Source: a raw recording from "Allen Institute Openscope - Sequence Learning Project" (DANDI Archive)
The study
Head-fixed mice on a running wheel passively watched three 2 s greyscale natural movie clips (A, B, C) while a multi-plane two-photon microscope imaged four visual cortical areas at two depths each. Random-order sessions came before and after training with a fixed A-B-C sequence. The study asks whether cortical neurons come to predict a learned sequence, and whether this is common to several areas.

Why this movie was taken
It is one of many recordings, not chosen for its content, from a training session (repeats 198-208 of 500, 20 min in; 3 earlier training sessions on record). Awake female mouse 703102, 142 days old, Cux2-CreERT2;Camk2a-tTA;Ai93(TITL-GCaMP6f); V1, 265 µm deep. GCaMP6f in upper-layer excitatory neurons brightens when a cell fires. Left: fluorescence, fixed contrast. Right: the same field as dF/F against each pixel's median in this clip, 0% (black) to +38% (white); flickering speckle is noise. Pixels are 1.21 µm. There are 142 frames over 0-59.32 s, about 0.42 s apart, each averaging 4 raw frames, so fast events are blurred; both panels are smoothed, and steady signals vanish on the right. Motion-corrected by the authors. Clips run back to back: B is on at 0 s; C starts at 0.8 s, A at 2.8 s, B at 4.8 s, each then every 6 s. Recorded running speed is 0 throughout.

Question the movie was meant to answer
Which cells, if any, change in fluorescence during the repeated sequence, when, and is any change tied to a particular clip or position in the sequence?

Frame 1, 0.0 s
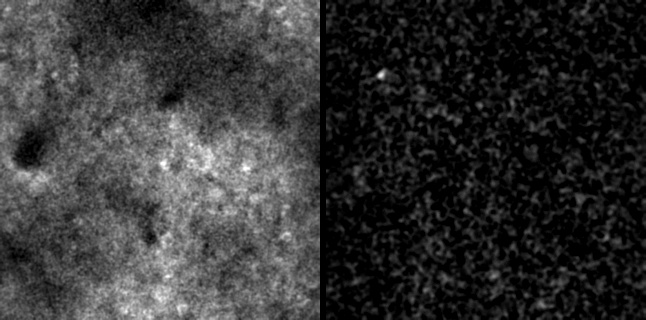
These are excitatory neurons of mouse primary visual cortex, deep in the upper layers (265 µm), packed among their own dendrites and axons. Cux2-driven GCaMP6f is present in many of them. When such a cell fires, calcium enters through voltage-gated channels and the sensor brightens within about a tenth of a second, then fades over several hundred milliseconds, so each signal trails the spikes behind it. In other work, layer 2/3 cells in awake mice fire sparsely and selectively, each driven by particular features in its small receptive field, and are also modulated by arousal and running. Here the mouse is stationary, and clips A, B and C repeat in fixed order, so a cell tied to one clip should return every 6 s. With the order fixed, clip content and sequence position cannot be separated.

Right now clip B is playing and the population is mostly quiet. The resting sensor gives a diffuse glow from somata and neuropil, interrupted by dark, unlabelled gaps that are probably blood vessels. One compact, roughly soma-sized source in the upper-left part of the field stands well above its own median, so probably one neuron is firing or has just fired. Fainter patches elsewhere are not separable from noise. A single event cannot yet be assigned to B.

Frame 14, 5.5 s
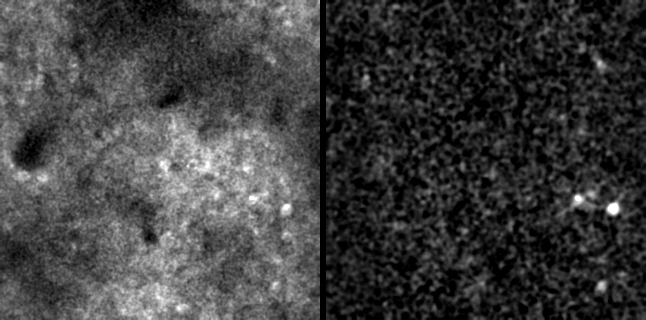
Different neurons take brief turns firing while most of the labelled population stays quiet, consistent with the sparse coding described earlier. Late in C, one soma in the lower half bursts strongly from 2.1 to 2.9 s, as a weaker cell brightens nearer the centre. At the change to A (2.9 s), an upper-left soma peaks while one near the centre and one beside the large vessel brighten. All have faded by 3.8 s, when one modest cell on the right is active. At 4.6 s, near the end of A, no soma stands out.

About 0.7 s into B, two neighbouring somata on the right become active, with a few weaker sources elsewhere. Faint thin streaks beside the pair are probably their dendrites. The tissue between somata also brightens from its low in late A (4.2-5.0 s), perhaps reflecting shared input to dendrites and axons at B. Resting structure stays as sharp as before, so a focus change is an unlikely cause. The cell active at 0.0 s is not evident here, but that was about 1.2 s into B, so this is not yet a fair repeat. Each response needs to return 6 s later.

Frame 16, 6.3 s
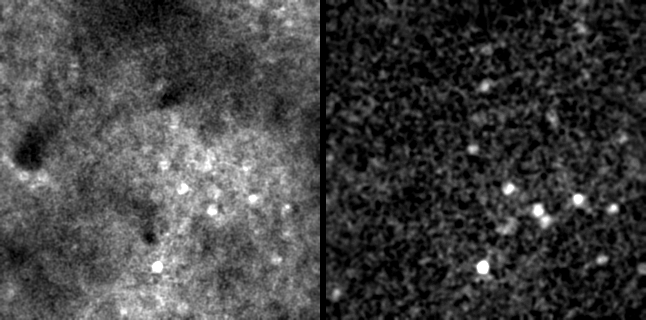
Clip B now recruits a larger group of neurons, the most seen at once so far. Between 5.9 and 6.3 s (1.1-1.5 s into B), one soma in the lower half brightens sharply, as do one near the centre and a touching pair to its right. Rises within one or two frames fit short spike bursts, probably as a feature of the clip crosses overlapping receptive fields. The cells need not be wired together. The soma near the centre also fired early in A (2.9-3.4 s), so it is not exclusive to B.

The two somata active at 5.5 s follow different courses: the outer one fades steadily, consistent with calcium clearance after its burst, while the inner one stays bright, so it probably kept firing. The diffuse tissue signal is slightly lower at 6.3 s than at 5.9 s, so general brightening does not explain the new somatic signals.

At 5.9 s, close to the same point in B as 0.0 s, a left-half soma brightens briefly. It lies about 55 µm from the cell active at 0.0 s, so it is a different neuron, and the first cell has not returned.

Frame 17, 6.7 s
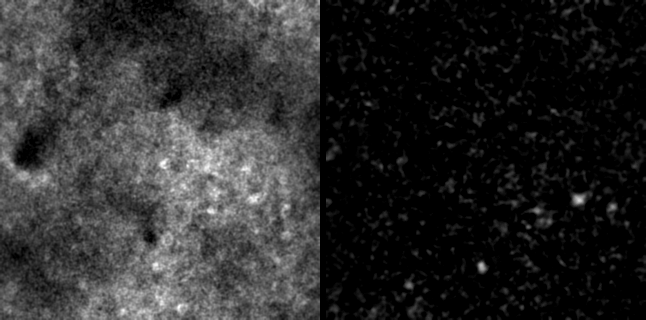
The B-recruited group dims together as the clip nears its end (1.9 s into B), probably because most of these bursts have ended and calcium is clearing. In one frame, the soma near the centre loses almost all its excess signal, the touching pair next to it becomes faint, and the strong cell in the lower half drops to a smaller, weaker source. The inner soma on the right is still the strongest, in keeping with its longer activity, and its outer neighbour persists weakly.

GCaMP6f can decay substantially within 0.4 s once spiking stops. The tissue between cells also falls, to below its usual level across the field. Resting structure remains as sharp and as well aligned as in the bright frames, so a focus shift or twitch is not a likely cause. A shared drop in neuropil activity, or in stray screen light, could explain it, and if tied to late B it should recur near 12.7 s. Two cells outlast the rest, so the group did not stop firing as one.

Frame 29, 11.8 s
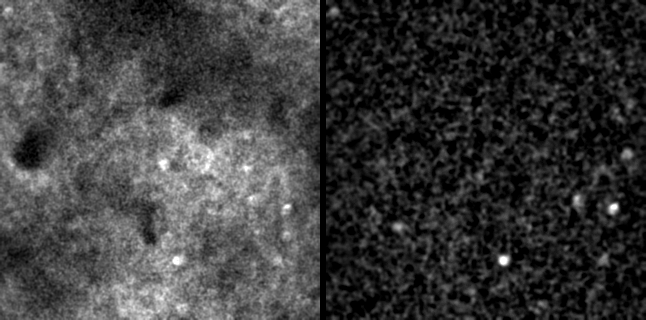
Several neurons now return at the phase where they fired one sequence earlier. In A (8.8-9.7 s), the soma beside the large vessel, one near the centre and two on the right brighten in the same places and near the same times as in the previous A (2.9-3.8 s). In B, the right-hand pair returns: the inner soma is already bright about 0.1 s in (10.9 s), and by 11.8 s it has weakened while its outer neighbour is strong, about 6.3 s after both were active in the previous B. Exposure blur hides whether the inner cell began before B, so this does not show prediction. The outer cell is also faintly active in A at 9.3 s, so it may not be exclusive to B.

Other cells fire between these events. The strong lower soma of 6.3 s keeps a signal into C until 8.0 s, right-hand cells fire early in C (7.6 s), and two lower neighbours fire late in C (8.4 s) with a lower-right soma that was also active late in the previous C (2.1 s). The bright lower soma at 11.8 s is not the one fading at 6.7 s.

Tissue fluorescence falls through A to a low at 10.1 s and rises in B, as one cycle before. Resting structure stays sharp and aligned, so focus does not explain it.

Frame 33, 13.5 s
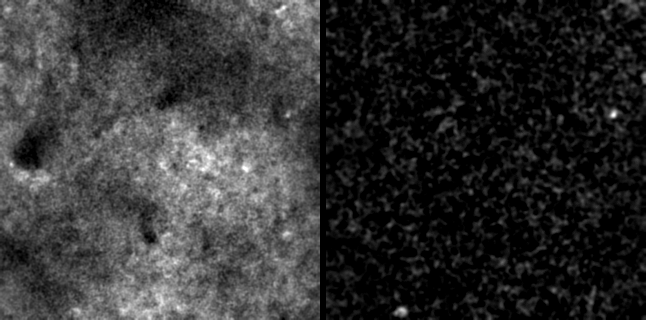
The B-related activity fades and separate small groups of neurons fire briefly around the change to C. The outer right soma falls from strong to faint by 12.2 s, and the lower soma weakens to a trace by 12.6 s, consistent with calcium clearance after short bursts. Among the weak sources at 12.2 s, two sit where members of the 6.3 s group fired, near the centre and at lower right, so that recruitment recurred only in part and weakly.

Two left-hand somata brighten at 12.6 s, late in B. At 13.0 s, about 0.2 s into C, three other left-half cells, including one beside the large vessel, are strong. Late B features or C onset could drive them; prediction cannot be inferred. This vessel-side cell is not the one active at A onset, which lies about 28 µm away. All three are lost by 13.5 s, when one upper-right soma and one at the lower edge are active; the latter was weakly active at 7.6 s, near the same phase of C.

Tissue signal is modestly reduced at 12.6 s, recovers at 13.0 s and is lower at 13.5 s, so a dip late in B is shallower and less regular than the fall in A.

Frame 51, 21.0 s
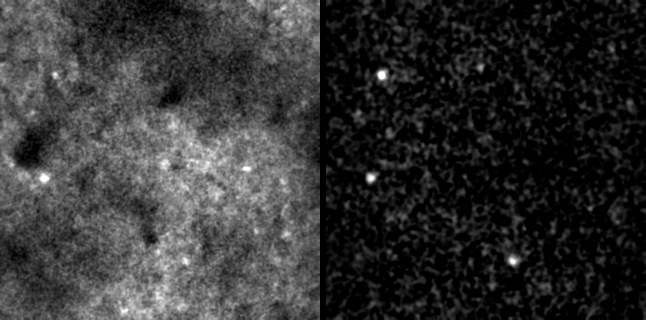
Late C becomes a repeating period for some neurons, and the start of A for another. A lower-right soma fires about 1.4 s into both C presentations here (14.3 and 20.2 s), as it did late in the two before (2.1 and 8.0-8.4 s). One of the two lower neighbours of 8.4 s joins it, more weakly, at 14.3 s. Three other somata are bright about 0.2 s into A (21.0 s), but the upper-left and lower ones were already bright at 20.2 s, so A did not start them. Only the soma beside the large vessel begins with A. It also brightened near A onset at 2.9, 8.8-9.3 and, weakly, 15.1 s, making it the best A candidate so far, although a feature at the very end of C could drive it.

The outer soma of the right-hand pair returns briefly at 17.7 s (0.9 s into B), its third B in succession, while the inner one barely rises. A lower-right soma fires late in B (18.5 s), as it did more weakly at 6.3 and 12.2 s, but it was also active in early A (15.1 s), so it is not exclusive to B.

Tissue signal falls in A to a low at 16.4 s, rises in B and dips again late in B (18.5 s), near the phases of earlier dips. Shared neuropil activity or screen-light leakage could each produce this clip-locking.

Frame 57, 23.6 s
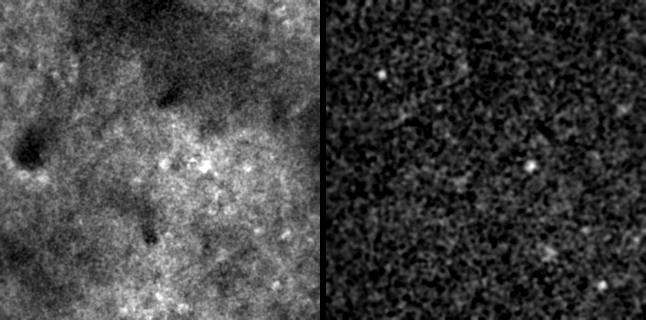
The three neurons bright early in A fall silent over different times, which suggests bursts of different length or strength. The vessel-side cell, which began with A, is lost by 21.5 s, and the upper-left cell by 21.9 s, while the lower cell, active since late C, fades steadily until 22.3 s, so it may have kept firing briefly. Only weak sources appear during the rest of A, and no soma stands out at 22.7 or 23.1 s, across the change to B.

About 0.8 s into B (23.6 s), a soma right of centre and one at lower right become active, and the upper-left cell brightens again, so it is not exclusive to A. Neither cell of the right-hand pair returns, after the outer one fired in three successive B presentations, so its response is not dependable.

The tissue signal is low in mid-A (21.5-21.9 s) and rises in B, near the phases seen in earlier cycles. This strengthens clip-locking, though shared neuropil activity and screen-light leakage remain indistinguishable here.

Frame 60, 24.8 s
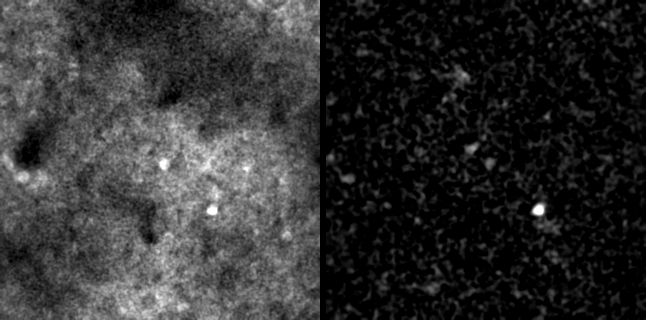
One neuron just right of centre in the lower half fires the strongest burst of this B presentation, after the three cells active at 23.6 s have fallen silent within one frame. It is faintly active at 24.0 s (1.2 s into B), very bright at 24.4 s, and still as bright against its surroundings at 24.8 s, at the change to C, so it probably kept firing. A thin process beside it at 24.4 s is probably a dendrite filling with calcium during the burst. A second soma near the lower edge is bright only at 24.4 s, so it probably fired fewer spikes. The strong soma sits where one of the touching pair fired at 6.3 s, also 1.5 s into B, so it is probably the same cell; the lower soma of 6.3 s lies far away. It was weak or silent late in the two B presentations between, and it fired in C at 8.0 s, so it is neither reliable nor exclusive to B.

Tissue signal drops at 24.8 s, again around the end of B, as in earlier cycles. This favours clip-locking, by shared neuropil activity or screen light, over chance. The strong soma's persistence shows that the drop does not hide large responses.

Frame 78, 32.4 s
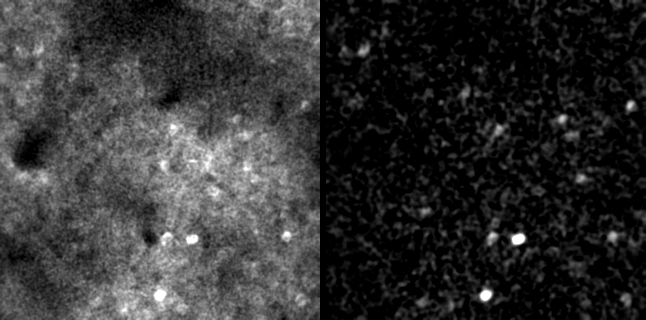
Late C now has the clearest repeating activity. At 26.1 s (1.3 s into C), the lower-right soma fires in its fifth C presentation in succession. Two lower-half somata join it. One of them is modest at 26.1-26.5 s and very bright at 32.4 s (1.6 s into the next C), and it fired near the same phase at 8.4 and 14.3 s. The other fires at 26.1 and 32.0 s, as it did at 8.0 s. The different strengths probably reflect trial-to-trial variation in spike number. The lower-right soma itself is silent in the C of 32.4 s, so even the best responder can fail. A strong soma nearer the lower edge is active there instead.

The vessel-side cell brightens at the start of A (26.9 s) for the fifth time running. Others are less consistent. The strong upper-left cell of 26.1 s does not return at 32.4 s. An upper-right soma gives the largest burst so far in B (29.4 s), is silent at 31.1 s and is strong again in C (32.0 s), so it is not B-specific.

Somatic activity is sparse later in A and absent at 28.6 s. Tissue signal is low then too, as at 4.6 s, the same phase of A, and recovers in B, further supporting clip-locking without identifying its source.

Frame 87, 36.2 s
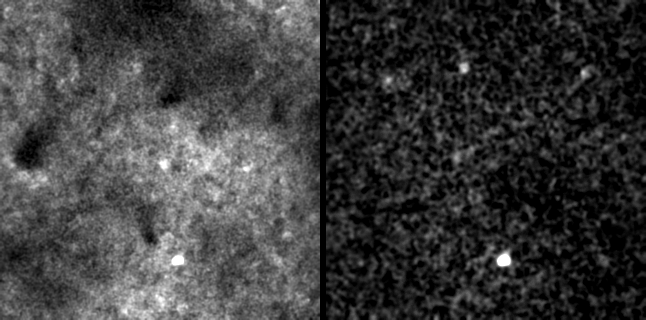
One neuron just right of centre in the lower half fires a strong burst late in B (36.2 s, 1.4 s into the clip). Its position is that of the lower soma bright at 11.8 s (1.0 s into B). It is not the late-B cell of 24.4 s, which lies about 75 µm away and is silent here. It also fired in C at 14.3 s and showed no clear burst in the B presentations between, so it responds to B only sometimes. It is silent at 35.3 s, so it does not respond to B onset but probably to a later feature. Of three weaker somata in the upper field, one has a thin, probably dendritic process.

Before that, the late-C neuron fades but stays bright at 32.8 s, at the change to A, and is gone by 33.7 s, consistent with calcium clearance after its burst. Two left-hand cells fire in A; the upper one was also active early in A at 21.0 and 27.3 s. The vessel-side cell misses this A. No soma stands out at 34.5 s.

Tissue signal again reaches its minimum late in A and climbs through B, further supporting clip-locking. The rise adds most where resting fluorescence is brightest, whereas a uniform haze of screen light would add the same everywhere, so activity in the labelled tissue is the better fit.

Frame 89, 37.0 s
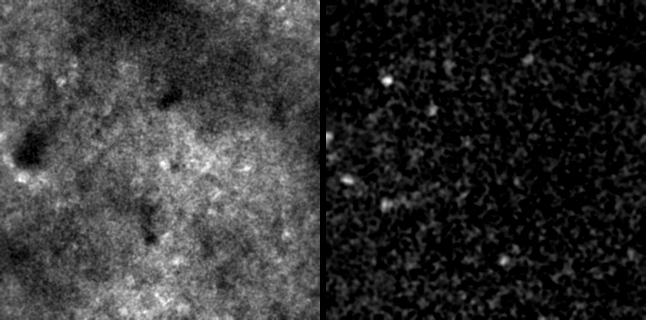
Neurons in the left half of the field take over as B gives way to C, and three of them are in the same places as at 13.0 s, the same phase. The lower late-B cell stays very bright through 36.6 s and shrinks to a weak trace at 37.0 s (0.2 s into C), as expected if spiking stopped near 36.6 s and calcium then cleared. One soma near the centre and one on the right brighten only at 36.6 s, still in B, so their bursts were brief.

By 37.0 s the cell beside the large vessel and two other left-half somata have appeared; one has a faint streak, probably a dendrite. All three fired together at 13.0 s, so they are probably the same neurons responding to one moment around the B-C change. The vessel-side one was faint at 24.8 s and none was evident at the other changes to C, so the response often fails. It is separate from the vessel-side cell that fires at A onset. An upper-left cell, weakly active since 36.2 s, strengthens, so C did not start it. Late B, C onset or prediction cannot be separated.

Tissue signal falls again around the end of B, supporting clip-locking.

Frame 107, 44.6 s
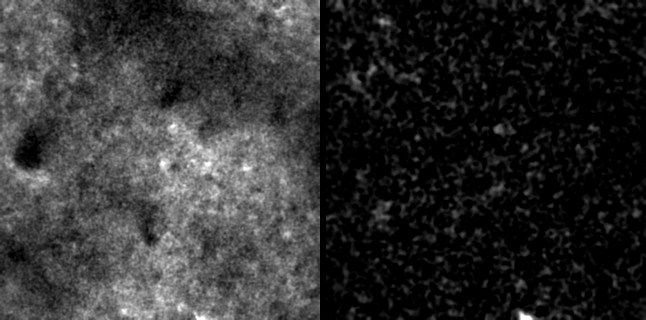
Individual neurons keep taking brief turns, and several return at their earlier phase of C. About 0.5 s into C, a soma at the right edge and one at the upper right fire strongly at 37.4 s and again at 43.3 s; both were active early in C at 1.3-1.7 s, and the right-edge one also at 25.7 s. Late in C, an upper-left soma fires strongly at 38.3 and 44.2 s, as it did at 26.1 s and weakly at 14.3 s. It is a neighbour of the one active at 37.0 s, not the same cell. The lower-half and lower-right cells that fired late in earlier C presentations do not return, so which cells respond varies between repeats.

After near-silence in mid-A (39.5 s), two adjacent right-hand somata brighten right at B onset (40.8 s) and are lost within a frame. They lie 24-39 µm from the earlier B pair, so they are different cells. Sensor lag would place some spikes late in A, so anticipation or a late-A feature is possible, but one event cannot show either. Neither late-B soma is evident at 42.1 or 42.5 s.

By 44.6 s a lower-edge soma dominates, late in C. Tissue signal again bottoms in A and peaks in B; it rises more in the right half at 42.1 s, which suggests some neuropil activity.

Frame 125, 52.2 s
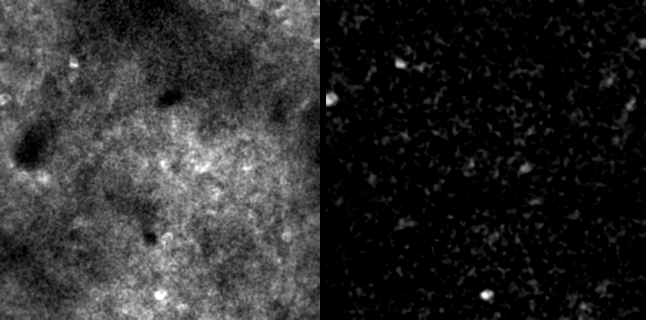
After two cells fire early in A (45.4 s), somatic activity all but stops through B. One of the two, on the right, fired at a similar phase of A at 3.4, 9.3, 15.1 and 27.3 s, so it is a plausible A responder. The lower-edge soma is lost by 45.9 s, and almost nothing stands out from 46.3 to 48.8 s. Both late-B cells are silent at their phase, so neither is reliable.

After one left-of-centre cell fires modestly in C (49.6 s), a scattered group fires late in C (50.1-50.5 s), including, weakly, the lower-right soma that had missed three C presentations, and a soma toward the lower edge that was strong late in C at 32.4 s. At 50.9 s, 0.1 s into A, the vessel-side cell returns after missing three A presentations. The upper-left soma beside it in time had begun at 50.1 s, so A did not start it, and it is not the upper-left cell of 21.0 s. By 52.2 s different left-hand cells are active, and the soma toward the lower edge is strong again; it is not the lower cell of 16.0 and 21.0 s.

Tissue signal is again low in mid-A, but it rises left of centre at 48.4 s and more toward the lower right at 50.9 s. This shifting pattern favours a neuropil contribution over screen light alone.

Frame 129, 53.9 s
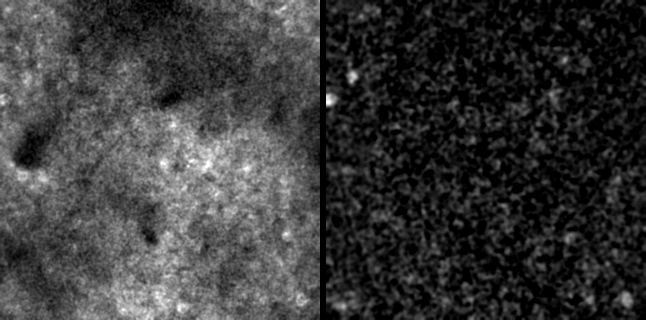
The neurons active in A fall silent by its end, and one other cell bridges the change to B. The upper-left, left-edge and lower somata of 52.2 s have all lost their excess signal by 52.6 s. The lower one is still visible at rest, so calcium clearance explains its loss better than defocus. A neighbouring soma nearer the lower edge is weakly active at 52.6 s, late in A, peaks at 53.0 s (0.2 s into B) and has lost its excess by 53.4 s. Its firing began before B, so a late-A feature or anticipation is possible, but one event cannot distinguish them.

The left-edge soma fires again from 53.4 s and is strong at 53.9 s, so it is not A-specific. A different upper-left cell joins it, with a weak one near the lower right corner. The right-hand B pair is not evident.

Tissue signal is lowest across the A–B change, then rises everywhere between 53.0 and 53.4 s, the same phase as before. This supports clip-locking, but neuropil input and screen light remain possible.

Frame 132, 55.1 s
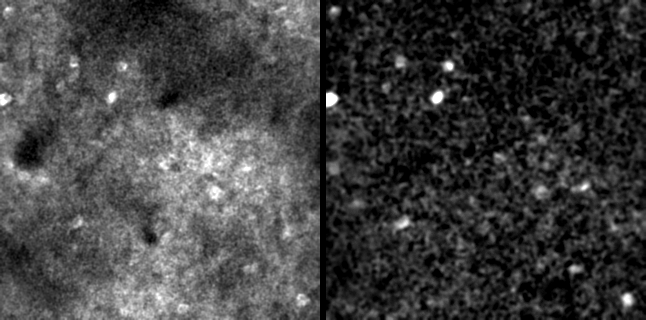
Left-half neurons again become active as B gives way to C, as at 13.0 and 37.0 s, but in different places. The three cells shared by those two events are not evident, so the region's activity recurs here through other neurons. They fire in staggered turns. At 54.3 s (1.5 s into B) one upper-left soma strengthens, a second appears and another fires below the large vessel; the first is lost by 54.7 s while the others fade. Two cells farther right begin at 54.7 s, still in B, and one is very bright by 55.1 s (0.3 s into C). C therefore did not start their activity; late-B features or anticipation could, with C possibly adding to it. A general rise in excitability, for instance from arousal, could also recruit so many cells.

The left-edge soma disappears at 54.3 s and returns strongly, so it probably burst twice. By 55.1 s, several lower and right-hand cells join.

Tissue signal drops at 54.7 s, again near the end of B, then recovers unevenly, strongest in the lower half, which fits some neuropil activity.

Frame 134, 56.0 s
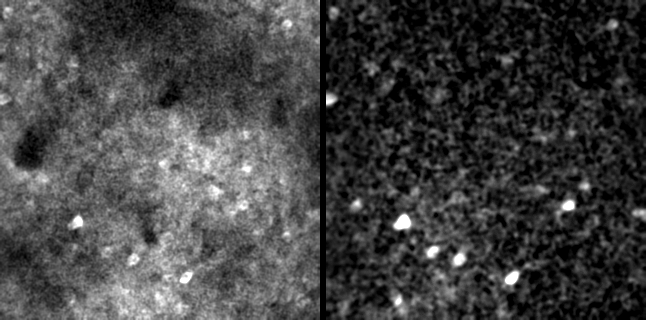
Firing moves from the upper-left neurons to a larger group in the lower half as C proceeds. The two strong upper-left somata fade to traces by 55.5 s and are lost or nearly lost by 56.0 s, fitting calcium clearance after short bursts, while the left-edge soma declines more slowly. A lower-left soma, weakly active at 55.1 s, strengthens through 55.5 and 56.0 s, so it probably kept firing. Two somata to its right and one nearer the lower edge become strong only at 56.0 s, 1.2 s into C. On the right, one cell fades as its neighbour brightens.

The later recruits probably respond to a feature within C, because they were not clearly active just after its onset. One of the two beside the lower-left soma burst strongly at the same phase of C at 2.1-2.5 s, though not in the C presentations between. The lower-half cell that fired late in C at 8.4, 14.3, 26.1 and 32.4 s is not among them, so lower-half activity recurs in C through changing sets of neurons. Resting structure stays sharp while these cells rise, so a focus shift does not explain them.

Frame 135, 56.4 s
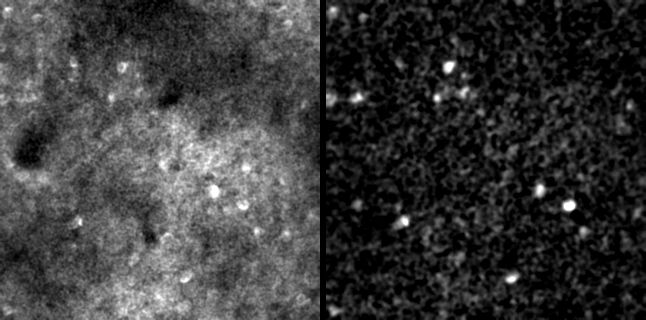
Late in C, 1.6 s into the clip, the lower-half neurons stop or slow their firing while a small upper-left group becomes active. Of the two neighbouring somata recruited at 56.0 s, one is lost and the other barely visible after a single frame, so their bursts were probably brief. The lower-left soma and the one nearer the lower edge weaken but remain clear, which fits larger calcium loads still clearing or a few further spikes. The fainter tail on the lower-left soma could be a proximal dendrite or a touching cell.

One right-hand soma stays strong, so it probably kept firing, and its neighbour toward the centre rises sharply. The lower-right soma that fired late in most earlier C presentations returns modestly, its seventh of ten. Above, one soma that was bright at 55.1 s brightens strongly again, with weaker ones around it and toward the left edge. The upper-left soma that fired late in C at 14.3, 26.1, 38.3 and 44.2 s is not clearly among them.

The tissue signal dips slightly, especially in the lower left, but simultaneous new bursts show that firing is changing hands, not just dimming.

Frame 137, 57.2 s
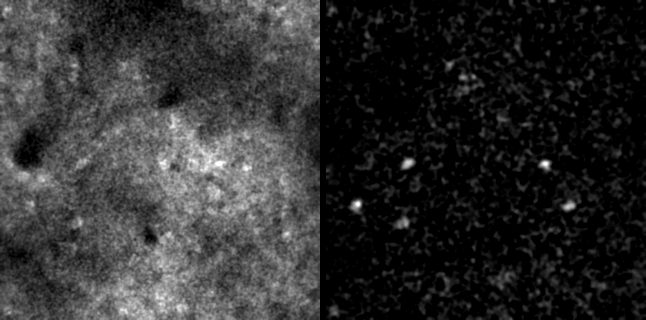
As C gives way to A, most of the late-C group falls silent and a few other neurons take over. The upper-left group and the inner right-hand soma lose most or all of their excess signal by 56.8 s, so their bursts were brief. The outer right-hand and lower-left somata outlast them and fade through 57.2 s, fitting clearance of larger calcium loads or a few last spikes.

A right-of-centre soma and one at lower right become strong by 56.8 s, around A onset, so with sensor lag late C probably drove them. The first then weakens slightly and the second nearly vanishes. By 57.2 s (0.4 s into A), one soma below the large vessel and another to its right have brightened; A onset could drive these, but so could late C. The first of them was also active at 54.3 and 55.5 s, so it is not tied to A. The vessel-side cell that fired near A onset in six earlier presentations, most recently at 50.9 s, is silent here.

Tissue signal falls at 57.2 s, as A begins, consistent with the clip-locked cycle.

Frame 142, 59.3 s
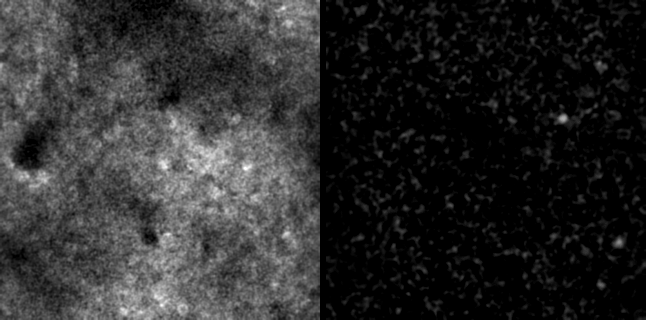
Neurons at lower right fire strongly in clip A, then fall largely silent after the change to B. At 58.1 s (1.3 s into A) two neighbouring somata there are very bright, with weaker cells nearby. This is the fullest mid-A response yet, so mid-A is not reliably quiet. The outermost soma is nearly lost by 58.5 s, whereas its neighbour, which had also fired around A onset, stays bright, rises slightly at 58.9 s and fades to a trace by 59.3 s, so it probably kept firing. It was active well before B, so B did not start it; one event cannot show prediction.

Right-of-centre and lower-left somata vanish at 57.6 s and return at 58.1 s. Other cells stay bright at 57.6 s and resting structure stays sharp, so repeated bursts are more likely than a focus shift. By 59.3 s one right-hand soma is modestly active.

Tissue signal is low at 58.5-58.9 s and recovers in B, as before. Over the whole clip the tissue cycle is the most consistent clip-linked change. Some single neurons also follow the sequence, though imperfectly: a lower-right soma fired late in seven of ten C presentations, and the vessel-side soma at the start of six of ten A presentations.

